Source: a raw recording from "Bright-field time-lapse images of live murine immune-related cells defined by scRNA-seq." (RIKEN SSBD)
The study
The depositors filmed single live mouse cells, then isolated each with an automated cell picker and profiled it by single-cell RNA sequencing, which assigned its type. One set covers three cell lines (T cell, leukemia, hematopoietic progenitor); the other covers primary blood CD4+ T, CD8+ T and B cells.

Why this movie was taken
It is one of many recordings pairing label-free images with a sequencing-defined cell type, not chosen for any event. This cell was assigned to the leukemia line; the lines were apparently imaged as a mixture (inferred from the file name). Greyscale bright field, Nikon Ti2-E, 20x objective, one focal plane, no reporter: brightness is optical contrast and depends on focus. 30 frames, 1 min apart, 0 to 29 min. The field is a 32 x 32 µm crop, enlarged 4x to 0.08 µm per pixel, with one fixed contrast and no frames dropped or averaged. The crop appears re-centred on the cell in each frame (inferred), so travel across the dish cannot be read. Any other cell in view is of unknown type. No treatment, stimulus or control is recorded; medium, temperature and substrate are unknown.

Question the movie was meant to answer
What do the shape, outline and internal texture of a cell of this type look like, and do they change over 29 min?

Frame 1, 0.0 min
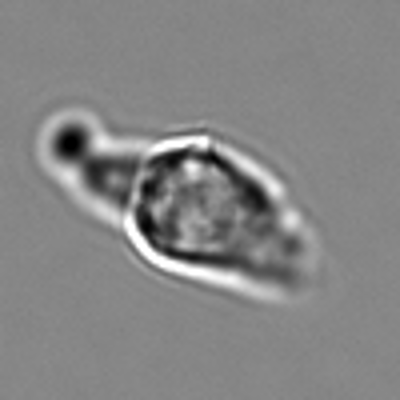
This is a single living mouse leukemia-line cell, probably of blood origin like the other lines in the mixture. In such cells a large nucleus fills much of the body, a thin layer of cytoplasm surrounds it, and a contractile actomyosin cortex lies under the membrane. In other motile leukocytes, actin polymerisation pushes a thin front forward while myosin gathers the rear into a narrow tail, the uropod. Without a reporter or stimulus, the movie can only probe spontaneous behaviour: whether outline and internal texture hold or remodel over 29 min.

The cell starts out polarised rather than round. Its body is about 9 µm wide and, with the tail, the whole spans roughly 24 µm. The mottled, rounded central region is probably the nucleus with overlying organelles. One end thins into a faint, weakly refracting margin, as a flattened, spread lamella would. The other end carries a tapered extension tipped by a compact, roughly 3 µm knob.

I read this as a front and a uropod-like tail, but a single frame cannot show direction of movement. The sharp line between body and extension also leaves open a bleb, attached debris or a fragment of another cell. Whether the extension changes together with the body will help decide.

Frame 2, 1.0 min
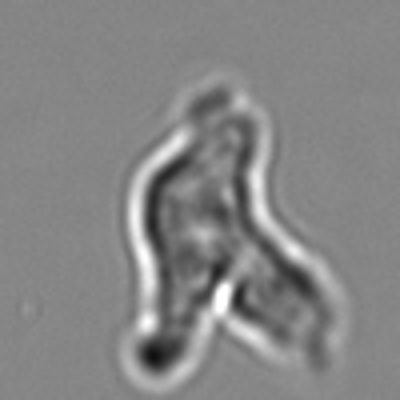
Within one minute the cell has rebuilt its outline from a compact body with a tail into a three-armed form, far too large a change for focus drift. Its projected area also grew by roughly a third, as a cell does when it flattens. Two arms, one opposite the knob and one about 10 µm long beside it, end in faint, weakly refracting margins like the earlier presumed front. They are probably two competing protrusions driven by actin polymerisation, as amoeboid leukocytes often make when no cue fixes one direction. A deep cleft separates the side arm from the knob-bearing arm.

The knob now merges smoothly with the body, without the earlier sharp boundary, which favours a uropod-like tail over debris. The rounded mottled region is no longer distinct, so the nucleus may have been deformed or the cell flattened, though a focus shift could also blur it.

The knob's bearing also swung by about 90°, while the side arm points within about 20° of the original front. The side arm may therefore be that first front, still in place, with the other arm a new front opposite the displaced tail. Alternatively the whole cell turned and the side arm is new. One-minute sampling cannot separate these, nor exclude a neighbouring cell forming the side arm or a tracking switch.

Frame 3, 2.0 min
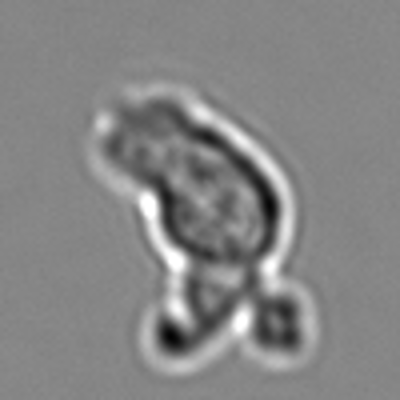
The cell has probably settled its contest between protrusions. The side arm has shortened from about 10 µm to a compact lobe roughly 4 µm across beside the tail, joined to the body by a narrow neck at most. The opposite end persists as a broad, weakly refracting front, now bent to one side. In other amoeboid leukocytes a dominant actin-rich front can suppress rivals while myosin pulls the losing arm in, and that would fit this speed. The collapsed lobe's dark, sharp outline suggests it thickened as it withdrew, rather than spreading flat.

The mottled region is rounded again, about 9 µm wide, with a distinct rear margin, so the nucleus-rich body probably rebounded after being deformed. Behind it a tapered wedge still links to the dense knob, which has now kept its form through two large remodellings, as a uropod tip would.

The sharp body–tail border has returned, so its earlier loss was weak evidence against debris. A separate fragment or neighbour forming the lobe remains possible.

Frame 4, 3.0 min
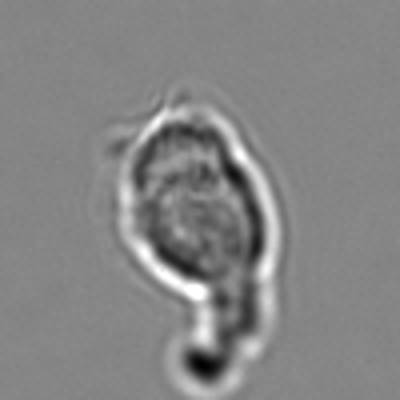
The cell has drawn in both its side lobe and its thick front, leaving a compact body on a single narrow stalk. The 4 µm lobe beside the tail is gone and no detached piece lies nearby. A small shoulder on the stalk may be its last remnant, so reabsorption now looks likelier than a separate fragment, though one drifting out of view is not excluded. The wedge has become a stalk about 3.5 µm wide, still ending in the dense knob. Myosin-driven contraction of the rear cortex could do this within a minute.

The bent front has collapsed into a body about 10 by 13 µm, so my earlier reading that one front had won was premature. Faint tips just outside the body suggest that thin membrane folds or retraction fibres remain there, or a new lamella is starting. Displaced cytoplasm probably filled out the body, where the mottled, nucleus-sized region persists with a less distinct rear margin.

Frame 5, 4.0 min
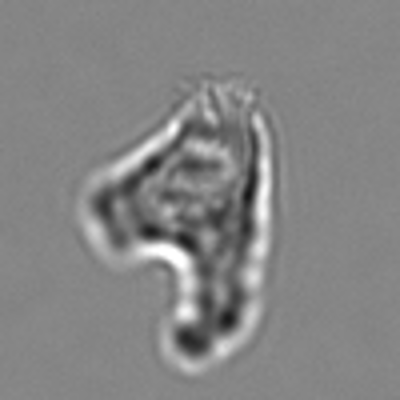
The cell has opened a new front after its brief rounding, broadening rather than lengthening overall. Opposite the tail it now ends in an open, fringed edge about 6 µm wide, with fine folds or spikes where the thick outline fades. This looks like a thin, ruffling lamella driven by actin assembly. It lies close to one of the two faint tips of a minute ago but well away from the other, so those tips may have been an early front, retraction fibres, or one of each. A blunt, thicker lobe has also pushed out from one flank. It could be a rival protrusion or a pressure-driven bleb, and a single interval cannot tell which.

Cytoplasm has probably flowed back into the tail. The body now tapers into a broader stalk without a sharp border, and the knob is less dense, sitting beside a second dark spot inside the same outline. That continuity strengthens the case that the knob belongs to the cell. The rounded mottled region has become angular and banded, so the nucleus was probably deformed with the body, although focus could contribute.

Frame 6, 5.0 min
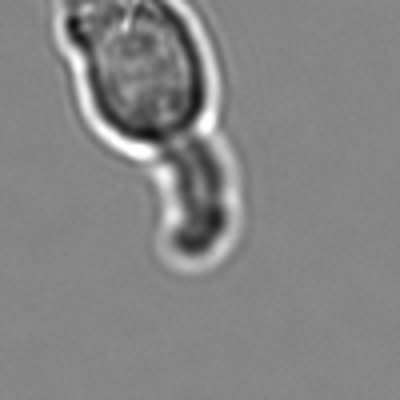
The cell has again gathered its bulk into a smooth, ovoid body and squeezed its rear into a narrow tail. The blunt lobe that stuck out beside the tail is gone from that position, and the body now ends in a rounded rear margin. From it the tail, roughly 4 µm wide and 10 µm long, leaves through a sharp neck. Cortical myosin contraction at the rear would probably do this, pressing cytoplasm and the nucleus forward. The mottled region has rounded up again, which fits a nucleus relaxing from its stretched shape.

The two dark spots at the tail tip have joined into a single curved cap, and a paler core runs from it up through the neck. This continuity further weakens the debris reading.

The front is cut off because the crop is now centred near the tail, so displacement cannot be read. A small shoulder and a bright fold ahead of the nucleus may belong to the ruffling front or to the displaced lobe.

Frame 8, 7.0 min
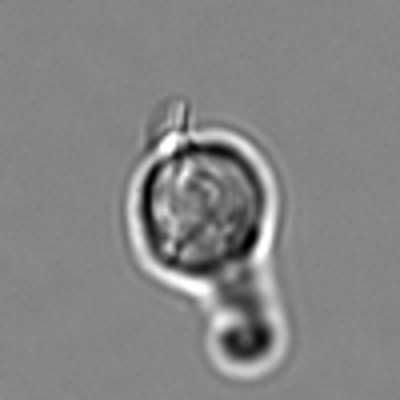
The cell put out a broad ruffling front and then withdrew most of it, while its body became nearly spherical. At 6 min a crinkled fringe at least 8 µm wide spread sideways from the body, well off the tail's axis, much as actin-driven ruffles do when they fail to grip. One minute later only a thin flap about 3 µm across remains, stiffened by a straight rib that may be a membrane fold or an actin bundle. It now lies opposite the tail. Protrusion shifted by about 80° while the tail swung only about 10°, so the front relocated around the body rather than being carried by a turn of the whole cell.

The body has rounded to about 10 µm, probably because cortical tension pulled the protruded cytoplasm back. Curved streaks inside could be nuclear lobes or overlying surface folds.

The tail outlasted this collapse, shortening from roughly 10 to 7 µm as its tip gathered into a ring-like knob behind a narrow waist. In this cell the rear is thus more stable than the front, as a myosin-rich uropod would be.

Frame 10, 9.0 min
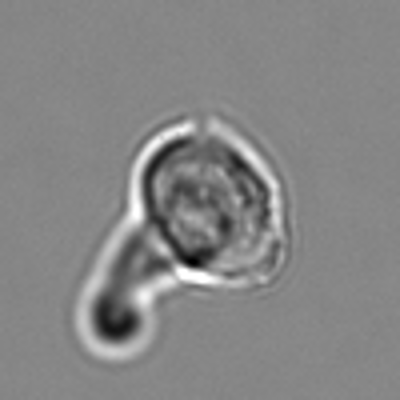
The cell has moved its protrusive front around its body while keeping the same rear. The ribbed flap opposite the tail was gone within a minute, replaced by a thicker, uneven cap beside that site. By 9 min the cap had been drawn in, and a thin, crinkled margin had spread from the flank roughly a quarter turn from the tail. The tail swung about 55° in the same sense but the front moved much further, so whole-cell rotation cannot explain it all. Actin assembly probably fades at one site and restarts at another; the thicker cap could instead have been a pressure-driven bleb.

The rear also remodels without being lost. The tail lengthened from about 7 to at least 10 µm and kept its dense knob, while its base widened into a wedge, probably filled by cytoplasm from the body. This supports a stable uropod-like pole, though its length and direction vary. The mottled, probably nuclear region now lies against the tail base, with paler cytoplasm on the side of the new front.

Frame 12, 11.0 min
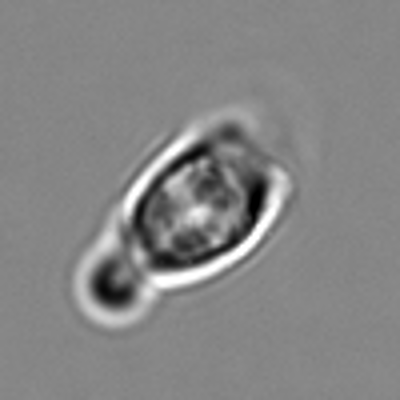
The cell spread a flat, granular lamella from its flank, then withdrew it and realigned its front with the tail. By 10 min the thin margin had grown into a pointed sheet at roughly a right angle to the tail. Granules, probably vesicles and other organelles, filled the flattened region while the rounded nuclear region became hard to distinguish. This supports the earlier reading of the margin as a new front.

By 11 min the sheet was gone and the body was a smooth ovoid with an open, weakly refracting edge opposite the tail. The tail's bearing hardly changed, so relocated protrusion explains this better than rotation of the whole cell. A faint arc beyond the edge may be a very thin lamella, or only a diffraction fringe.

The tail shortened from about 10 to 6 µm, bringing its knob against the body. Rear actomyosin contraction probably returned the wedge's cytoplasm forward. The mottled region, now compact again with coarse patches, probably rebounded too, though focus affects its texture.

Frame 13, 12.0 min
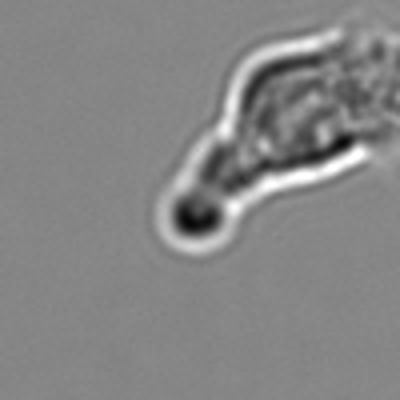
The cell has extended again along its existing tail-to-front axis, this time without moving its front to a new site. The open edge opposite the tail at 11 min has become a broad, granular, weakly refracting region about 9 µm across, where the thick outline fades on both sides. Actin assembly probably pushed this lamella out, and organelles followed into the flattening cytoplasm. The crop cuts off its leading edge, so its full length and any net advance cannot be read. A front here makes the earlier faint arc more plausibly a thin lamella, without ruling out diffraction.

The rear changed with it. The sharp border beside the knob has opened into a funnel of cytoplasm, while the dense knob and the tail's bearing stayed nearly the same, again fitting a persistent uropod-like pole. The rounded mottled region has given way to irregular patches and bands, so the nucleus was probably stretched or hidden by overlying organelles; focus could contribute.

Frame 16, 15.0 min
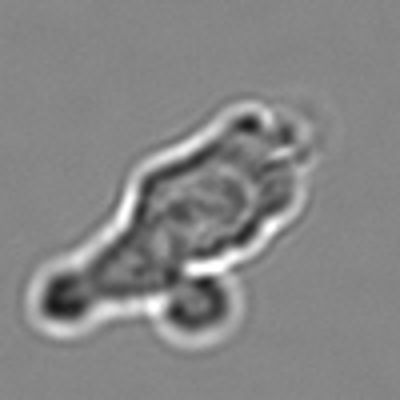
The cell spread its front sideways into a fan, then narrowed back onto its tail-to-front axis. By 13 min the lamella along that axis had been drawn in, the body had widened to 12-13 µm, and a small granular protrusion, cut by the crop, stood out to one side of the old axis. At 14 min the cell formed a broad front with a straight edge and an upper flap crossed by a rib. Actin assembly was probably active along much of this margin before contraction of the flanks focused it. By 15 min only a small folded front remains, with a fainter rim beyond it.

The rear changed abruptly in the last minute. The tail, thickened at 14 min, now has a broad cytoplasm-filled base, and a ring-like lobe about 4.5 µm across sits beside it. This recalls the 2 min side lobe and may be the fan's withdrawn flank, though a bleb, a fragment or a neighbour could look alike. The knob at the tail tip keeps its dense, curved form and its bearing to within a few degrees, whereas the lobe lies about 55° away and closer to the body. The tip knob is therefore probably the original one and the lobe the newcomer.

The rounded nuclear region, about 8 µm wide, again has a clear curved margin toward the front.

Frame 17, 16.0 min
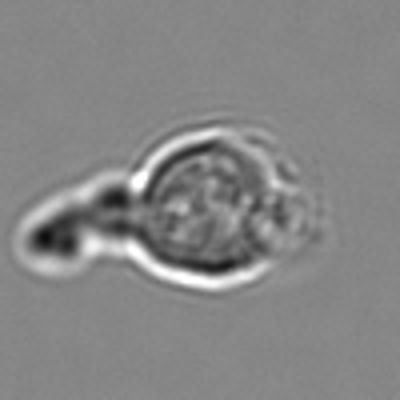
The cell has contracted its broad rear wedge into a narrow tail and gathered its bulk into a nearly round body, about 11 µm across. The 15 min side lobe no longer stands apart. No separate piece remains in view, which favours a cell-owned lobe over a fragment, though drift out of view is possible. The tail, about 9 µm long, now has one thickening near the body and another at its tip. The inner thickening may be the lobe drawn into the tail base, but its densest part sits on the opposite flank of the tail from the lobe, so it could equally be cytoplasm caught in the narrowing neck. Rear actomyosin contraction probably squeezed the wedge's cytoplasm forward, and the mottled, probably nuclear region rounded with the body.

Opposite the tail, the cell pushes out a small granular front about 5 µm wide where the thick outline opens, with thin folds along the adjacent flank. Actin assembly probably drives it, with organelles entering from the body. The tail swung by about 20° and the front by nearly 50° in the same sense, so whole-cell turning may contribute here without explaining all of the shift. The front–rear axis persists, and the terminal knob is probably still the original tail tip.

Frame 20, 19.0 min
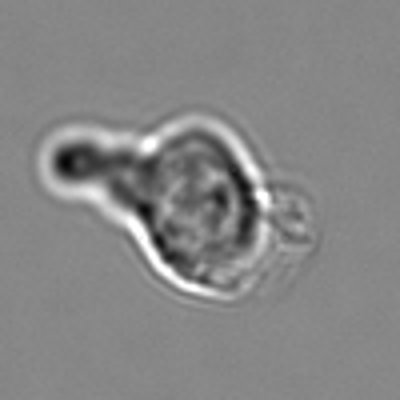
The cell stretched along its front–rear axis, then contracted and renewed its front elsewhere. By 17 min the body was a spindle about 16 µm long, drawn at the front into a thin, pointed process. Actin-driven extension probably pulled the deformable nuclear region out with it. A minute later cortical contraction had probably recovered a body about 10 µm wide, and the front had broken into crinkled folds and finger-like projections.

From 16 to 18 min front and tail swung roughly 40–45° in the same sense, which fits turning of the whole cell. By 19 min a thick outline closes most of the former front, and a thin flap about 3.5 µm across stands on the adjacent flank. The tail swung back much less, so protrusion probably restarted there.

The two tail thickenings have given way to one dense knob, supporting reabsorption of the side lobe. A 3 µm blister at the tail base at 17 min was gone by 18 min. It was probably a pressure-driven bleb, although a membrane fold could look similar. Cytoplasm has since refilled the tail base.

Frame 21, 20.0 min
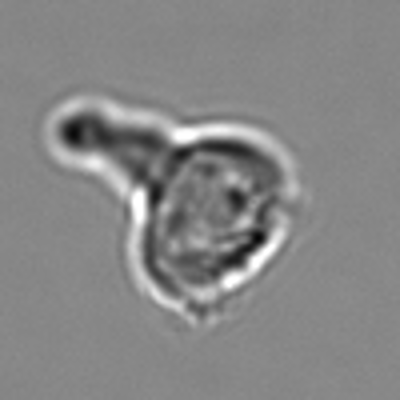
The cell has pulled in its thin flap and rounded up again, leaving no broad front. Its body, about 14 µm long at 19 min, is now roughly 12 µm across. Where the flap stood there is only a shallow notch with a softened outline, probably a remnant of the withdrawn sheet. The flap was therefore short-lived, as expected if its actin assembly faded before it gripped, while cortical contraction smoothed the margin.

A small spiky tuft, about 2 µm wide, has appeared roughly a quarter turn away. It lies near the crinkled margin seen a minute ago, so it may be a new protrusion starting there or leftover folds and retraction fibres.

The tail kept its dense knob and wedge-shaped base, tilting only about 15°, again making the rear the steadier pole. The probable nucleus has a clearer curved rear margin, and a dark internal patch persists beside its front side, so the texture was only partly rearranged; focus may have sharpened it.

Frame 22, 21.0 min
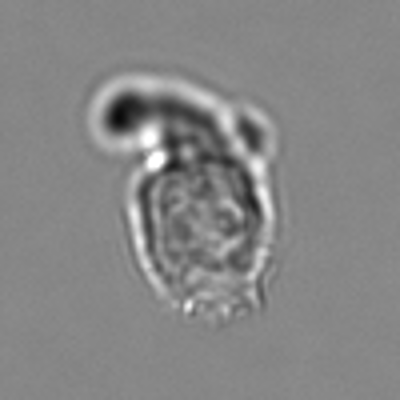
The cell has turned the small tuft into a proper front and brought its rear round behind it. Where the tuft stood, the thick outline now opens into a crinkled, granular margin about 7 µm wide. The tuft was therefore more likely a starting protrusion than retraction fibres, probably broadened by actin assembly while the neighbouring notched flank was smoothed.

The tail base shifted by roughly 50° around the body to lie nearly opposite this front, but the dense knob lagged, so the tail now hooks sideways. This fits rear cortex and cytoplasm realigning with the new axis while the tip trails or briefly sticks; some whole-cell turning could contribute.

A small dark lobe, about 2.5 µm wide, has appeared beside the tail base. It resembles the earlier blister and may be a pressure-driven bleb, though a membrane fold or fragment is possible. The probable nucleus lies between front and tail, slightly elongated, and its compact dark patch is now ring-like, a change that focus alone could produce.

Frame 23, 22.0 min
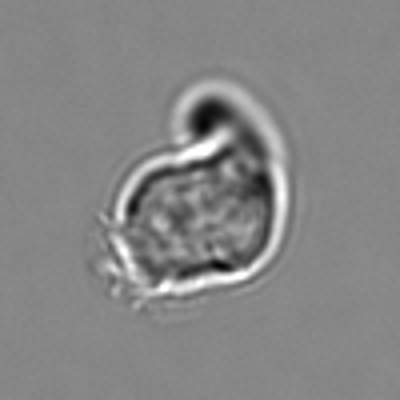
The cell has kept its bent tail but swung its whole front-rear axis and gathered its body into a smooth, compact form about 13 by 11 µm. Tail base and knob both shifted by about 40°, and the front moved in the same sense by about 70°. Whole-cell turning could explain the shared part of this change, but the front's extra shift needs protrusion to have relocated as well. The former front margin is now mostly closed by a thick outline, and protrusion is confined to a narrow, spiky fringe on the adjacent flank. A straight fold crosses its base. The fringe could be actin-rich ruffles or folds left as the 21 min lamella withdrew.

The tail still hooks, now curling close over the body with only a narrow cleft between them. Its tip has therefore not straightened behind the new axis, as simple trailing would predict. The small lobe beside the tail base has merged into a smooth flank, which favours a reabsorbed bleb or fold over a fragment.

Mottling now spreads through most of the body, and the ring-like patch and clear nuclear margin are lost. The nucleus may have turned or deformed, although focus could contribute.

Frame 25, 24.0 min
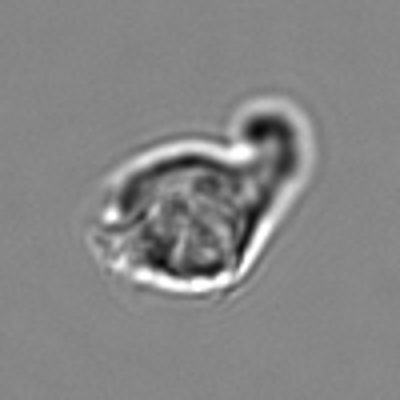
The cell withdrew its fringe, then pushed a new front out near the same place, while cytoplasm moved into the tail and back. By 23 min the spiky fringe had shrunk to a thin flap against a rounded body about 11 µm wide. The tail's stalk had swollen into a granular column about 5 µm wide, set off by a notch on each flank. Cortical contraction of the body probably forced cytoplasm through this neck.

By 24 min the flow had probably reversed: the tail is shorter and narrower, and the body extends to a pointed, folded margin about 4 µm wide. Actin assembly probably drives this lamella. The front's bearing has hardly changed since 22 min, while the tail swung about 35° to lie more nearly opposite. That is the rear realigning, not whole-cell turning, although the hooked tip persists.

The rounded mottled region seen at 23 min now shows streaks and patches, from a deformed nucleus, overlying surface folds or focus.

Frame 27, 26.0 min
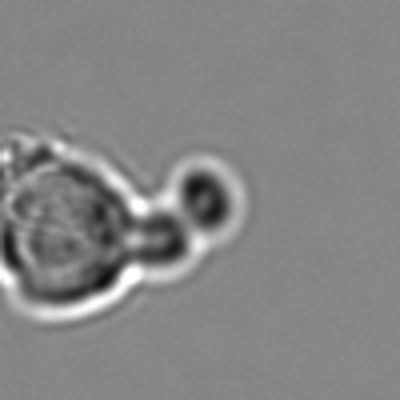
The cell stretched along its front–rear axis, then contracted into a round body with a pinched, two-beaded tail. By 25 min it was about 18 µm long, with a narrow, pointed front. Granular cytoplasm had filled much of the tail base, while a ring-like knob about 4 µm across stayed beyond a sharp border.

By 26 min the body is about 11 µm across. The tail has become a short lobe behind a tight neck, followed by the terminal knob. Rear actomyosin contraction probably pushed most cytoplasm forward and trapped some between two constrictions. A pale gap separates knob from lobe. A thin bridge could be unresolved, so shedding is possible but not shown. The knob has swung outward from the body, loosening the hook.

The probable nucleus regained a clear, rounded margin, consistent with recovery from stretching, though focus contributes. A crinkled margin on the forward flank suggests renewed ruffling, but the front is cropped and net advance cannot be read.

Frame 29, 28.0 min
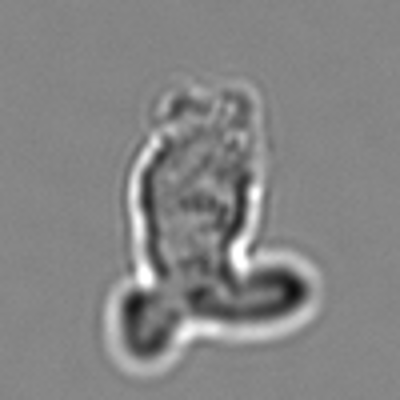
The cell has redirected its front by roughly a quarter turn and now drags two rear lobes. At 27 min a pointed, folded lamella rose from the flank that was crinkling at 26 min, while a smooth, granule-poor lobe about 7 µm wide bulged opposite the tail. By 28 min the mottled contents, probably including the deformed nucleus, fill a column about 8 by 16 µm that ends in a ruffled front. Actin assembly probably led and the bulk followed. The smooth lobe is probably cytoplasm left at the old front, though it could be a bleb.

The old tail persists at nearly a right angle to the new axis, so its tip lags as it did at 21 min. It joins the body broadly, so the knob was not shed at the 26 min gap. A second, 4 µm-wide lobe trails beside it, either the contracting smooth lobe or an enlarged small blister seen at 27 min; one-minute sampling cannot tell. Its fate will test whether the cell keeps one rear.

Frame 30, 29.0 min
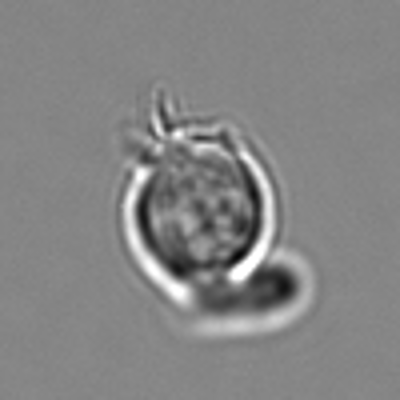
The cell has contracted its 16 µm column into a nearly round body about 11 µm across and is back to a single rear. The second lobe is gone with no detached piece in view, so it was probably reabsorbed into the body or tail base, though drift out of view is possible. The old tail outlasted it. Its dense knob still points sideways, while its base now opens beneath the body, roughly opposite the front. Cortical actomyosin contraction probably drove this rounding within a minute.

The front has shrunk to a spiky fold about 4 µm long, a ridge along the margin and a faint side flap, either remnants of the withdrawn lamella or new ruffles. Coarse mottling again fills a rounded, probably nuclear region, as in earlier contractions, although focus contributes.

Over 29 min, then, this cell repeatedly extended and rounded, with short-lived fronts and a longer-lasting, remodelling rear. Neither outline nor texture was fixed, and whether this made it migrate cannot be read.

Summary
This leukemia-line cell behaves as a spontaneously polarised amoeboid cell. Actin assembly probably pushes out thin fronts, while cortical actomyosin contraction probably rounds the body and squeezes cytoplasm out of the rear. It began with a tapered tail and dense knob (0 min), formed three arms at 1 min, and had gathered into a compact body by 3 min. It then repeatedly extended and contracted. It was longest or most spread at 1–2, 15, 17 and 28 min, and its body was compact at 7, 11, 22–24 and 29 min; projected area varied about 1.6-fold.

Fronts lasted only minutes and often restarted on another flank (6–11, 19–21, 27–28 min). Some reorientation fits whole-cell turning (16–18 min and part of 22 min), but at 7 and 22 min the front moved much further than the tail. In neutrophil-like cells, front sites compete for dominance and local negative feedback destabilises an established front (PMC10553818); something similar may act here. A tail was present throughout, though it shortened, filled with cytoplasm, pinched and hooked sideways (21–24, 28–29 min). Side lobes seen at 2, 15 and 28 min no longer stood apart a minute later and were probably reabsorbed. The mottled, probably nuclear region deformed during extension and rounded again on contraction.

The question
The movie answers this clearly for this cell and only partly for its type. The cell has a granular, mottled body about 9–14 µm across when compact, a thick refracting outline that opens at thin, folded fronts, and a narrow, dense-tipped tail. All of these change within a minute. Outline change is plain between 0, 5, 15, 21 and 29 min. Texture also changes, from a clear rounded mottled region (0, 5 min) to a curved front margin (15 min), a ring-like patch (21 min) and coarse mottling (29 min), but focus contributes.

Five other recordings give a limited comparison. Two further leukemia-line cells also kept a tail while their fronts ruffled, whereas a third was round and tailless from about 10 min. One T-line cell stayed round with a nearly constant outline, and one progenitor-line cell hardly changed. A ruffling front and lasting tail are thus common among these leukemia-line cells but not universal, and one cell from each other line cannot show that they mark the type. Re-centring, which locks onto the tail in several frames (5, 12–14, 26 min), hides migration.

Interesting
1. The rear outlives every front. A stable uropod-like pole may hold polarity while fronts compete. In other leukocytes, ERM proteins at the uropod promote RhoA–ROCK contraction and help suppress pseudopods elsewhere (PMC7073024), and some human leukemic B-cell lines form pronounced uropods (PMC9763939). Persistence is fairly certain; uropod identity is moderate. The tip knob probably stayed the same one through 15 min, since it kept its form and bearing. Test: image labelled myosin, phospho-ERM and F-actin, then inhibit ROCK.

2. The tail tip lags behind the new axis and hooks (21–24, 28–29 min). It may be lifted off the dish, or stick locally. Its halo is weaker and slightly broader than the body's, but this was so before it hooked too, and small size could explain it. The two other tailed leukemia-line cells trail a thin fibre from the tail tip, as an adhering rear would; none is visible here. The hook is clear; height and adhesion are guesses. Test: z-stacks with a membrane dye, and interference reflection microscopy on adhesive and non-adhesive surfaces.

3. The mottled region deforms and recovers within about a minute, which could mean a soft, elastic nucleus. Confidence is low to moderate, because focus and organelles also alter texture. Test: live DNA dye with z-stacks every few seconds, comparing lamin A/C levels and stiffness across the three lines.

